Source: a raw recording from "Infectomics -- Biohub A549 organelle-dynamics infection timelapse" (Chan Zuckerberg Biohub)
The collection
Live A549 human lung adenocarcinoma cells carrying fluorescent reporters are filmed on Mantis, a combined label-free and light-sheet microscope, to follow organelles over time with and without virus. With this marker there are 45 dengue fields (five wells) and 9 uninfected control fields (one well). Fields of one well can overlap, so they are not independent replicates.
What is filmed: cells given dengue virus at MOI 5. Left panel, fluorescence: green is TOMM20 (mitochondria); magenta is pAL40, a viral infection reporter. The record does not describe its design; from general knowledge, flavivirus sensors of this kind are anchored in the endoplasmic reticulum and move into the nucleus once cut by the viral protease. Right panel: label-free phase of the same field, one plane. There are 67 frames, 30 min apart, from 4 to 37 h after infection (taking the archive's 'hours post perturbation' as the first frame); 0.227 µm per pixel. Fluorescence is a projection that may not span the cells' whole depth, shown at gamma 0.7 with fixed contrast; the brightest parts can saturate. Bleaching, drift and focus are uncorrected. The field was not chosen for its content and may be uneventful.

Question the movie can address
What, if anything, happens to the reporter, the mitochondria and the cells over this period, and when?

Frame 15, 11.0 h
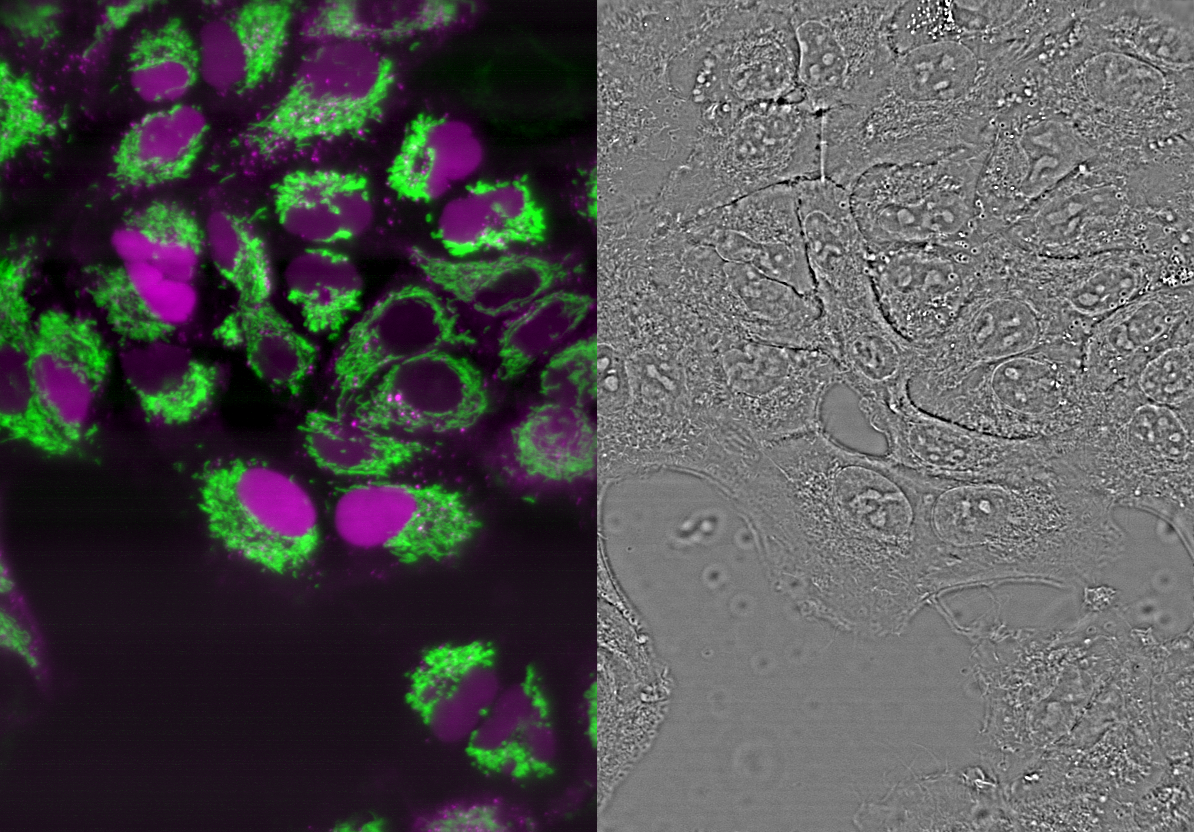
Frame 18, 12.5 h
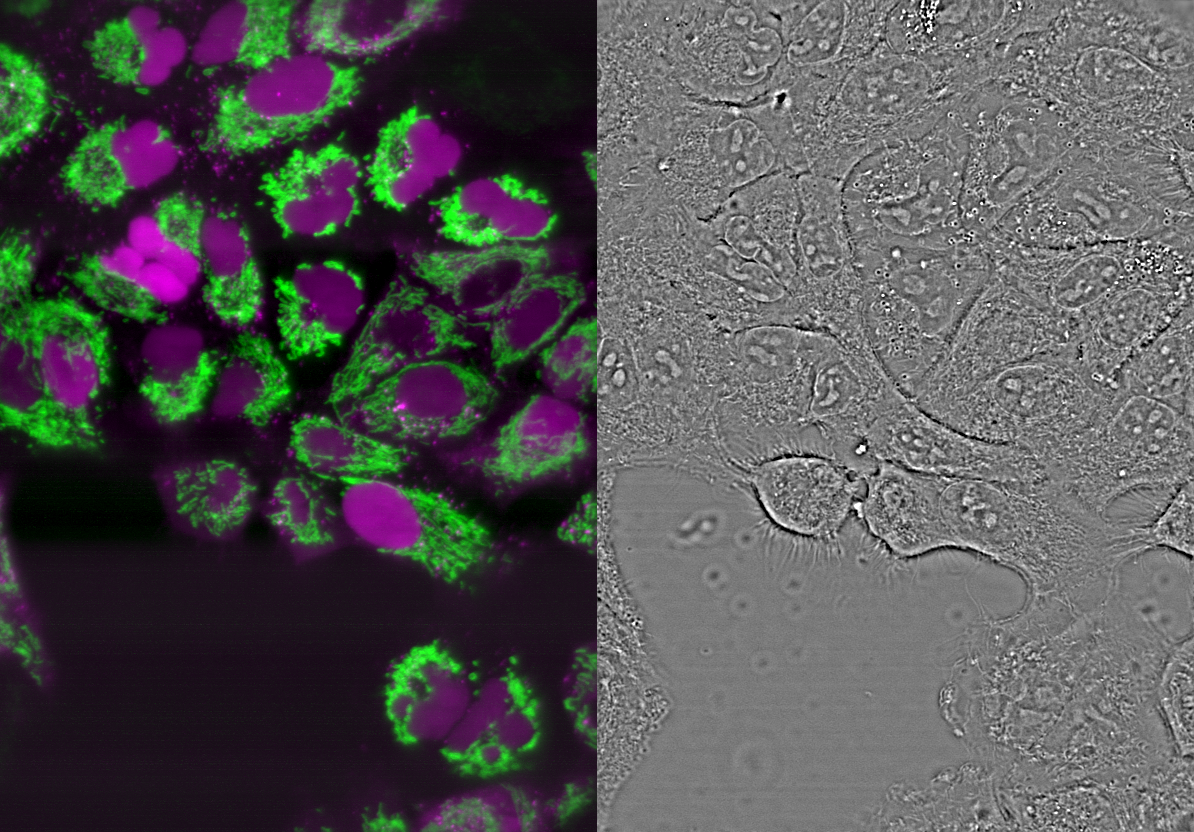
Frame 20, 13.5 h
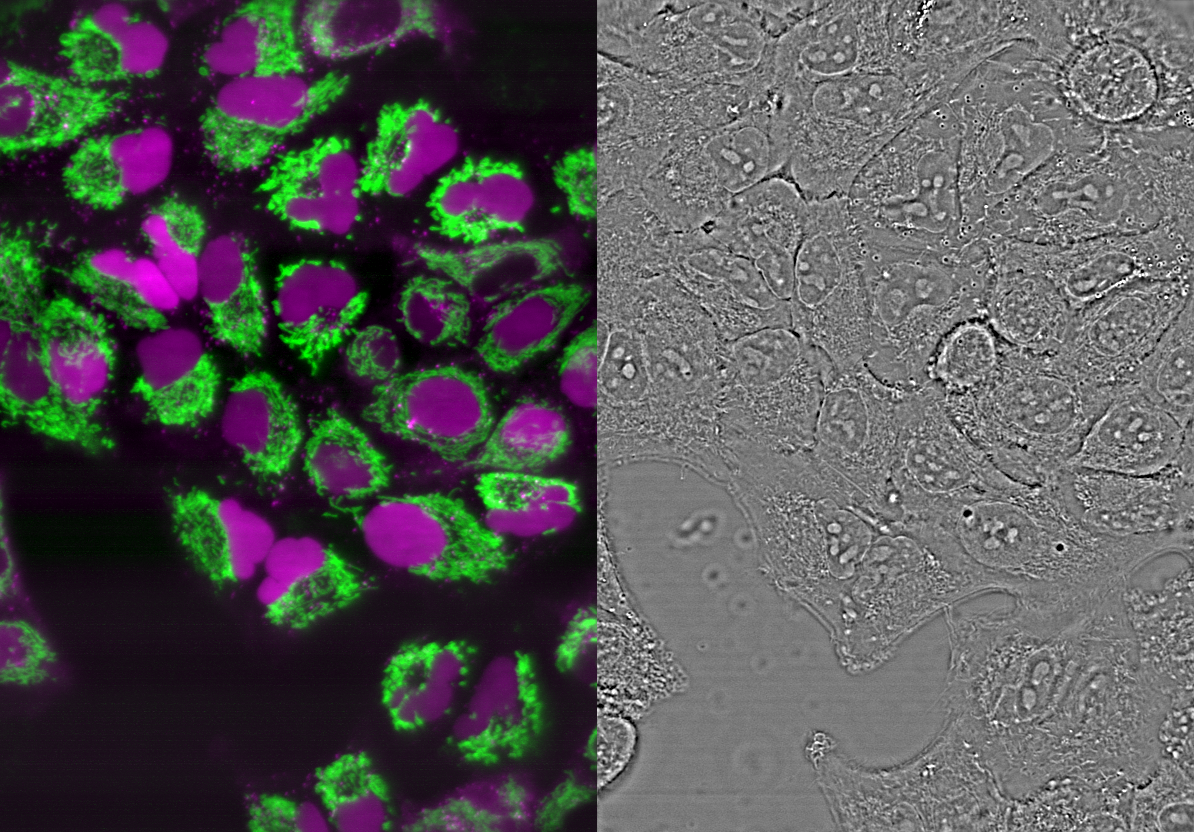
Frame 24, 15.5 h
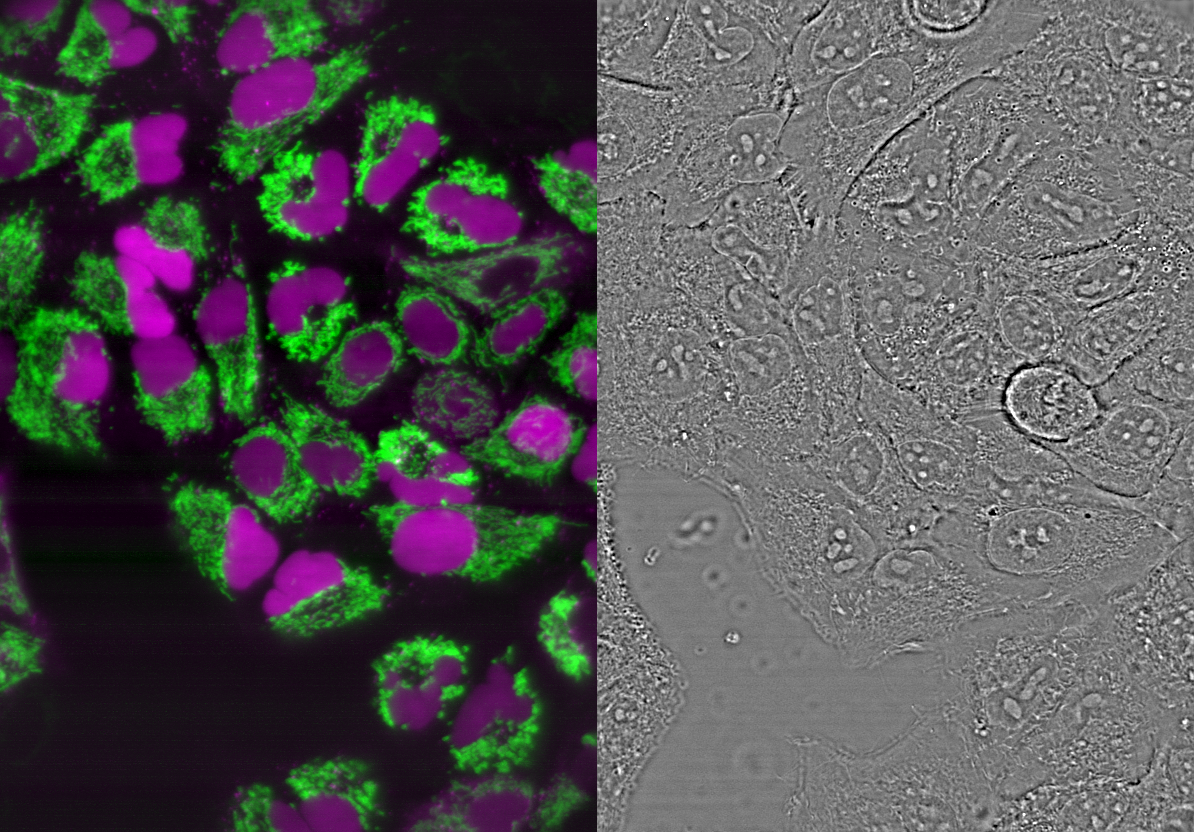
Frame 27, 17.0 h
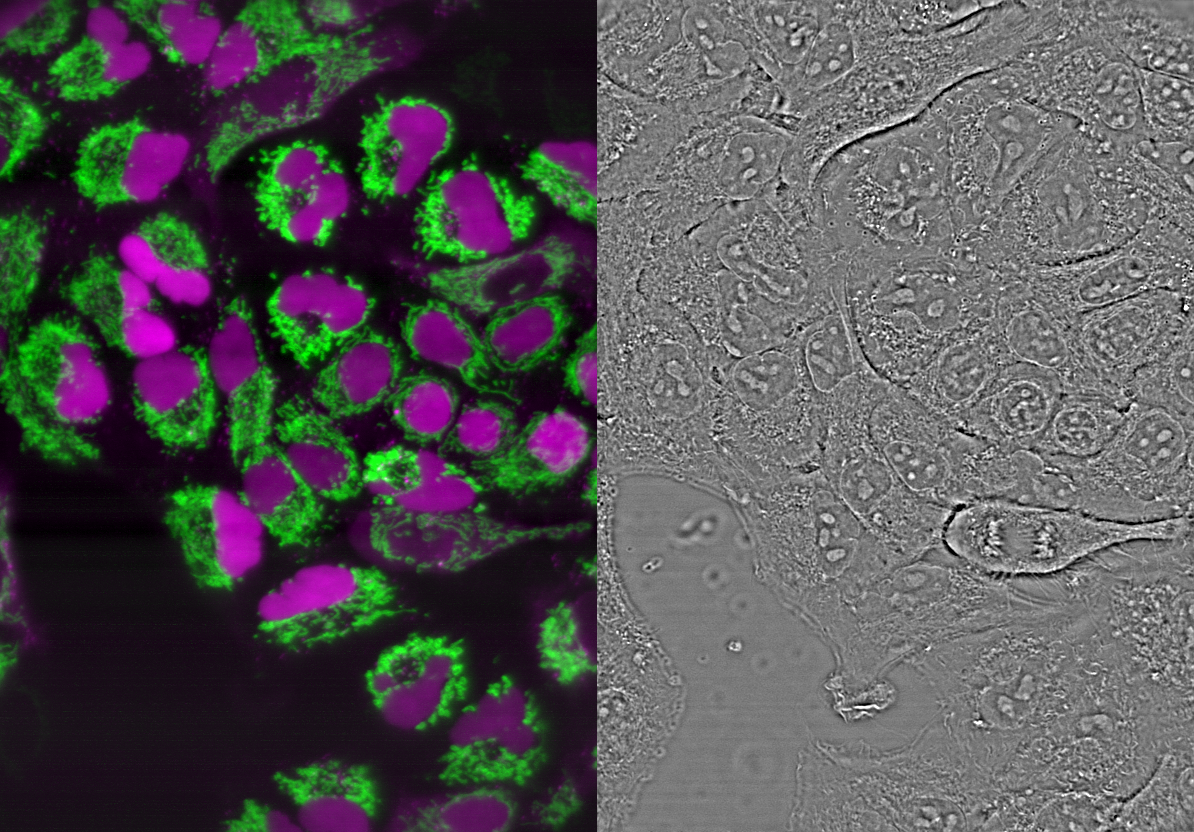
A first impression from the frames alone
Two sister cells share nuclear shape, organelle layout and a non-blebbing mode of death about 3.5 h apart. Seen: following the central cell's daughters from 10.5 h, they appear to become the upper and central horseshoe-nucleus cells. Both have thick, bright TOMM20 mitochondria and a nucleus curled around a mitochondria-poor pocket, and both nuclei rotate. Both die by rounding, with reporter lost to a faint haze and TOMM20 left as dots, at 29 h and about 32.5 h. The bleb clusters with pAL40 lumps seen in other deaths are largely absent. Inference: an inherited state, such as mitochondrial load, viral dose or TOMM20 expression, may set both the architecture and the route of death. The notes treat these two deaths as unrelated. Known: sister cells often respond alike in other death assays, so the similarity could be general rather than viral. One pair proves nothing.

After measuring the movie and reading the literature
Sister cells look alike and die alike
Two daughters of one dengue-exposed lung cell kept the same bent nucleus and bright mitochondria and died in a similar way 3.5 hours apart, but only 2 of the 3 sister pairs seen to die matched, and sister cells of this line were already known to tend to die alike.

The test this claim needs, sister pairs against reporter-matched neighbours over many fields, could not be run. What I can say is that 2 of 3 sister pairs seen to die matched, and one pair carrying the same visible traits did not.

The description of the chosen pair holds. The central cell rounds at 10.0 h and has two daughters by 10.5 h, which can be followed frame by frame as the two horseshoe-nucleus cells. At 18.5 h their nuclei are equally indented (solidity 0.86 each; field median 0.95) and their mitochondria are among the brightest. The mother had both traits at 4 h, before reporter entered the nucleus, and indented nuclei and very bright cells occur in an uninfected field. The architecture is therefore best read as pre-existing, not as shown to be viral.

The upper sister dies at 29.0 h, the lower at 32.5 h. Each rounds, loses reporter within one or two frames to a faint haze and keeps TOMM20 as dots, without the reporter lumps of blebbing deaths. The upper one does have a few peripheral protrusions. Projection depth could fade a lifted, rounded cell and hide lumps; phase confirms the deaths but is one plane. Cause and mechanism are untested.

Against the inherited-fate reading: two random deaths here fall within 3.5 h about half the time, so the timing says nothing. The neighbouring sister pair disagrees: one blebs and fragments at 21.5 h, the other vacuolates and rounds with haze at 30-30.5 h. A lower-right cell with similar traits survives. A B4 pair differs so far, one dead with lumps and one alive at the end. For it: haze deaths are 3-4 of 13, so a matching pair is a 4-8% event by chance, though this pair was picked because it matched; in well A4 a bright sister pair loses reporter in the same 30 min interval, again as haze, but phase was not seen; and 3 of 4 dying cells in the bright cluster took the haze route against at most one of nine others, a post hoc, unblinded count.

The record reports no such analysis. The nearest paper I opened is direct: tracked A549 sisters under a toxin shared apoptosis-like or necrosis-like death in 101 of 126 pairs, by my sum of its table, and shared vacuoles (PMC6039982). Mitochondrial content is a published correlate of death in other assays (abstracts). What remains new is only the dengue setting, on three pairs.

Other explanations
(a) Pure chance, no lineage effect (about 15%): timing fits; mode match 4-8% by chance, but the pair was picked because it matched; the discordant pair supports it; the A4 pair losing reporter in the same 30 min interval argues against.
(b) A trait of a wider group of bright-TOMM20, indented-nucleus cells sets the route (about 8%): 3 of 4 such dying neighbours round with haze, against 0-1 of 9 other deaths (Fisher p=0.014-0.052, post hoc, unblinded, cells related). Common ancestry of the four predates the movie and is unknown. A similar cell at lower right survives.
(c) Local contact (about 4%): debris of the cell that died at 21.5 h lies over the upper sister's pocket from about 22 h; none seen on the lower sister.
(d) Imaging (about 3% for the whole death match): a rounding cell may leave the projected depth, which would fade it and hide lumps, and the single phase plane can miss blebs above it. Rounding, granularity and later corpses in phase show that the deaths themselves are real. Identity swap is excluded by gap-free frames.

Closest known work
Nearest, opened: PMC6039982: same cell line, A549, tracked under a marine toxin; sisters tend to die by the same apoptosis-like or necrosis-like mode (Table 1; my sum 101 of 126 pairs, 80%), and sisters share inherited vacuoles; lobulated nuclei are also reported after toxin. Differs: toxin, not virus; 94 h; not paired with a mitochondrial or viral reporter. Left as new: only the dengue setting, with 2 of 3 pairs.
PMC5785974 and PMC6428895 (abstracts only): mitochondrial content varies between clonal cells and correlates with TRAIL death or survival, in the first also with time to death.
PMC6303304 (abstract only): sister-cell correlations in a division and apoptosis timing platform.
PMC10754076 (partly opened): flavivirus gathers ER in a perinuclear compartment, a candidate for the pocket; my search terms found nothing on indented nuclei, and here the indentation precedes nuclear reporter.

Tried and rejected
Not run: sister-versus-neighbour comparison at equal reporter level, blind scoring, infected-versus-control death concordance; no tool calls remained and 3 pairs would not settle it. Automatic nuclear linking jumped to neighbours for the upper-right pair and after deaths, so those tracks were not used; deaths were measured at fixed hand-set positions. Two rendering calls failed and were rerun. The final A4 sheet was computed but not displayed, so A4 rests on a check and signal traces. Field A3 was not opened. Death modes were scored by eye, unblinded; the 13-death list includes one less certain right-edge haze death (hence 3-4) and omits some deaths at the left margin that could not be followed. Control phase was sampled every fourth frame.

